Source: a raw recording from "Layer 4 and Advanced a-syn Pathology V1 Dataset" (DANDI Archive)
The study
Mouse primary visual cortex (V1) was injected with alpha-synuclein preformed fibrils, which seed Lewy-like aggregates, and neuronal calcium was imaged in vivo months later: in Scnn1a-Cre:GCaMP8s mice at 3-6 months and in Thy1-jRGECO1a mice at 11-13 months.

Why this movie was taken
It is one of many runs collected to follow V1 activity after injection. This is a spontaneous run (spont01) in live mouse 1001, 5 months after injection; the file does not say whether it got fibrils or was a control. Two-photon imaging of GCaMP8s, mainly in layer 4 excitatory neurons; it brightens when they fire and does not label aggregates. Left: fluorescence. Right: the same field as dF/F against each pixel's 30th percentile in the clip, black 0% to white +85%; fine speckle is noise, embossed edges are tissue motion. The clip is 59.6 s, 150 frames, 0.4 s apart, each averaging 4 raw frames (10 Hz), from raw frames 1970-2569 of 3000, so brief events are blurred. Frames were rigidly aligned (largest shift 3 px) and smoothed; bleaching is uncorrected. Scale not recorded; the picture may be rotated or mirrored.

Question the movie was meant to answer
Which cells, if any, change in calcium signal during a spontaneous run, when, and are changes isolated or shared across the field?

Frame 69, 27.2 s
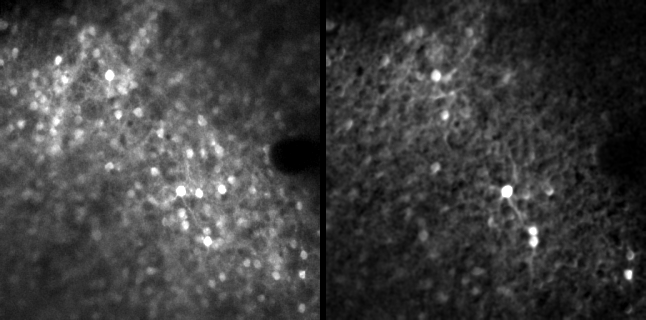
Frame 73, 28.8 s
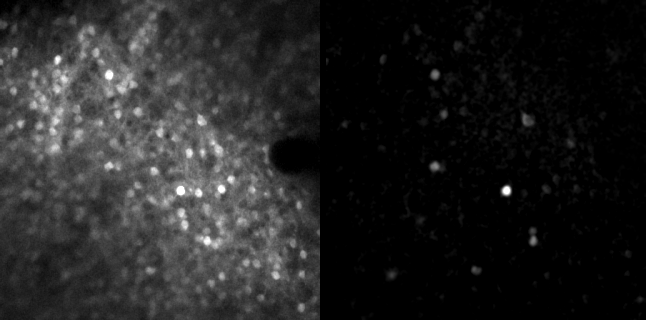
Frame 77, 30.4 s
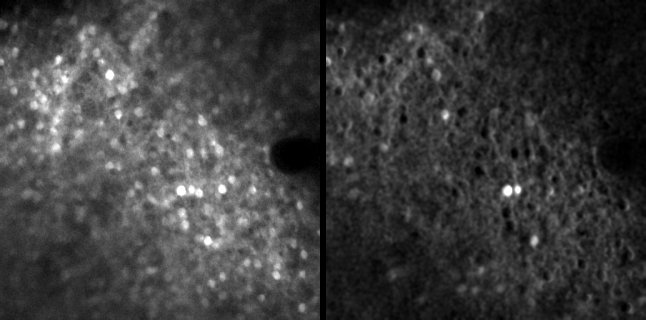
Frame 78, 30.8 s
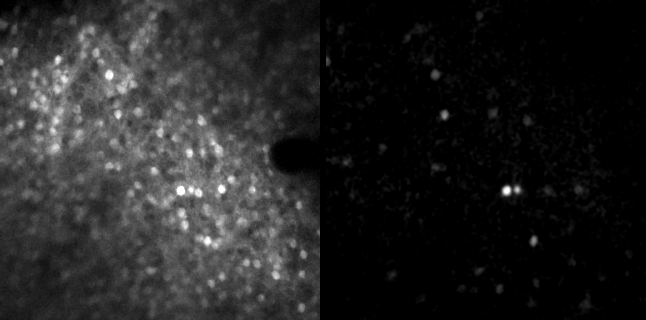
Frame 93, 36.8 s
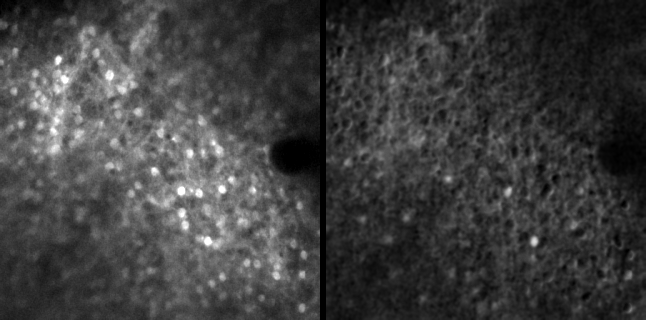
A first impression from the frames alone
The territory of the 27.2 s burst appears to be reactivated at 49.2 s. Seen: at 27.2 s the bright mid-band neuron, processes on opposite sides and two touching somata near its lower process light up. At 30.4 s the neuron fires with its small neighbour, and fine streaks appear in tissue where the upper process ran. At 49.2 s the bright pair returns within an elongated local patch that broadly overlaps the earlier process territory and extends toward the touching pair. The rest of the field has no comparable patch. Inference: this could be a recurring local ensemble or the same neuron's dendritic tree refilling with calcium. Displacement at 49.2 s could create edges, but it does not readily create so localised a bright patch, and the pair outlasts the haze.

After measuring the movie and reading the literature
Neuron's upper process relights amid local glow
A bright nerve cell in mouse visual cortex lights up again 22 seconds after a strong burst, together with a short stretch of a process above it and a brief column-shaped glow, but most of the cells that joined the first burst do not return; this was seen once, in one clip.

Against the finding first. Most of the 27.2 s burst does not return at 49.2 s: of the 8 cells detected then, 2 were detected at 27.2 s, and neither lies in the patch. The lower touching cell is silent, the upper reaches a third of its earlier level on a slightly displaced blob, and the lower process is not above its local null. The small neighbour took no part at 27.2 s. The test that a recurring ensemble needs, pattern recurrence in the raw 3000-frame run, cannot be run here; in this clip the coarse pattern recurs no better than chance.

What returns is the bright neuron and the near part of its apparent upper process. The neuron goes from 0.01 to 0.37 between frames 123 and 124. Along a path drawn at 27.2 s, the three strongest frames of 150 are 69, 124 and 77, exactly those the reader named. They share a sideways shift of about 0.4 px, so shift could have been the cause; removing displacement and brightness leaves the same three on top, and similarly shifted or simulated frames do not reproduce them. Ownership is inferred and weakened by one result: the soma's largest rise, at frame 21, lit no clear process.

The glow is real, once. It is the strongest local haze at its place among 150 frames and the largest neuropil onset by area in five movies at every threshold tried, though only 5th to 12th by peak. Smaller ones are common, so the reader's claim that it is unmatched holds for that moment and for area only.

The plainest account is a neuron whose proximal dendrite fills with calcium in some strong firing, as known in V1 layer 5, inside a local neuropil event that involves several neighbours. The glow is probably not that neuron's tree alone, since a higher somatic signal at 30.4 s came without it.

Could processing have made it? Averaging four raw frames blurs timing, so order within 0.4 s is unknown and nothing can be said about who led. The right panel clips at +85% and embosses motion, so I rebuilt dF/F from the left panel with non-rigid registration. The clip is a fifth of the run, so rarity is known only for one minute. A single plane cannot exclude a crossing fibre. Nothing links the event to alpha-synuclein: this mouse's injection is unknown.

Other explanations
1. Recurring local ensemble: about 10%. For: bright neuron, cell (163,221) and edge cell (302,276) rise at both 69 and 124; the fine footprint of 69 best matches 124 outside its own event (r=0.23, null sd 0.06), though some frames' best chance matches reach 0.32 (90th percentile 0.23). Against: pair absent or weak, small neighbour silent at 69, 2 of 8 cells overlap; coarse match r=0.55 is below the typical best match (median 0.63). 
2. The process is a crossing fibre, or belongs to the small neighbour, which rises at 77 and 124: about 30% together. For: single plane; frame 21 failure. Against the neighbour: it is silent at 69, when the process is brightest, and at its later rise at 134 the process is weak (0.022). 
3. Whole glow is the one neuron's dendritic tree: about 15%. For: it straddles the soma. Against: frame 77, with higher soma signal, lacks it, though the soma rose little there; other cells rise with it. 
4. Motion, focus or averaging artefact: about 5%. Displacement tests above argue against it. A small focus change cannot be excluded, but would be expected to affect more than one patch.

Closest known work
Nearest: PMC6974354 (opened, passages read). V1 layer 5 GCaMP6: dendritic calcium strongly coupled to the soma, about 40% of somatic events fading with distance. Same: soma and near process light together, far part lost. Differs: layer 5, sparse labelling, apical tuft, many events. PMC5519560 (opened, passages read): V1 layer 2/3 neuropil patches, broad correlations. Same: neuropil signal; differs: statistical, layer 2/3, no single restricted event. PMC8376248 (opened, passages read): recurring layer 2/3 ensembles, many repeats; same idea as rival 1. PMC8643497 (opened, passages read): after striatal alpha-synuclein fibrils, layer 2/3 somatosensory correlation rises during whisking, not at rest; no comparable patch in those passages. PMC5078743 and PMC11861588 (not opened, abstract openings): vertical clustering and column-like clusters in mouse V1; a possible basis, untested. Left as new: only one large, column-shaped spontaneous neuropil event in a layer 4 line, without a demonstrated repeat.

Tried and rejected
Bright-soma trace from the left panel: saturated, right panel used. First coarse patch ranking: dominated by long-lasting bright cells (x34,y195), replaced by an onset test with somata masked, then repeated at five thresholds. Displacement as cause of patch or process: rejected. Coarse template recurrence: no better than chance matches. Clustering of cell events at 124: 3 of 26 inside versus 5 of 328 outside, Fisher p=0.015, but the ellipse was drawn after seeing the patch, and other frames hold up to 7 active cells in an ellipse, so not used. Process as a steady readout of soma rises: not supported. Same cells in other runs of mouse 1001: no field match. Not runnable: the raw 10 Hz 3000-frame recording, other depths, stimulation.

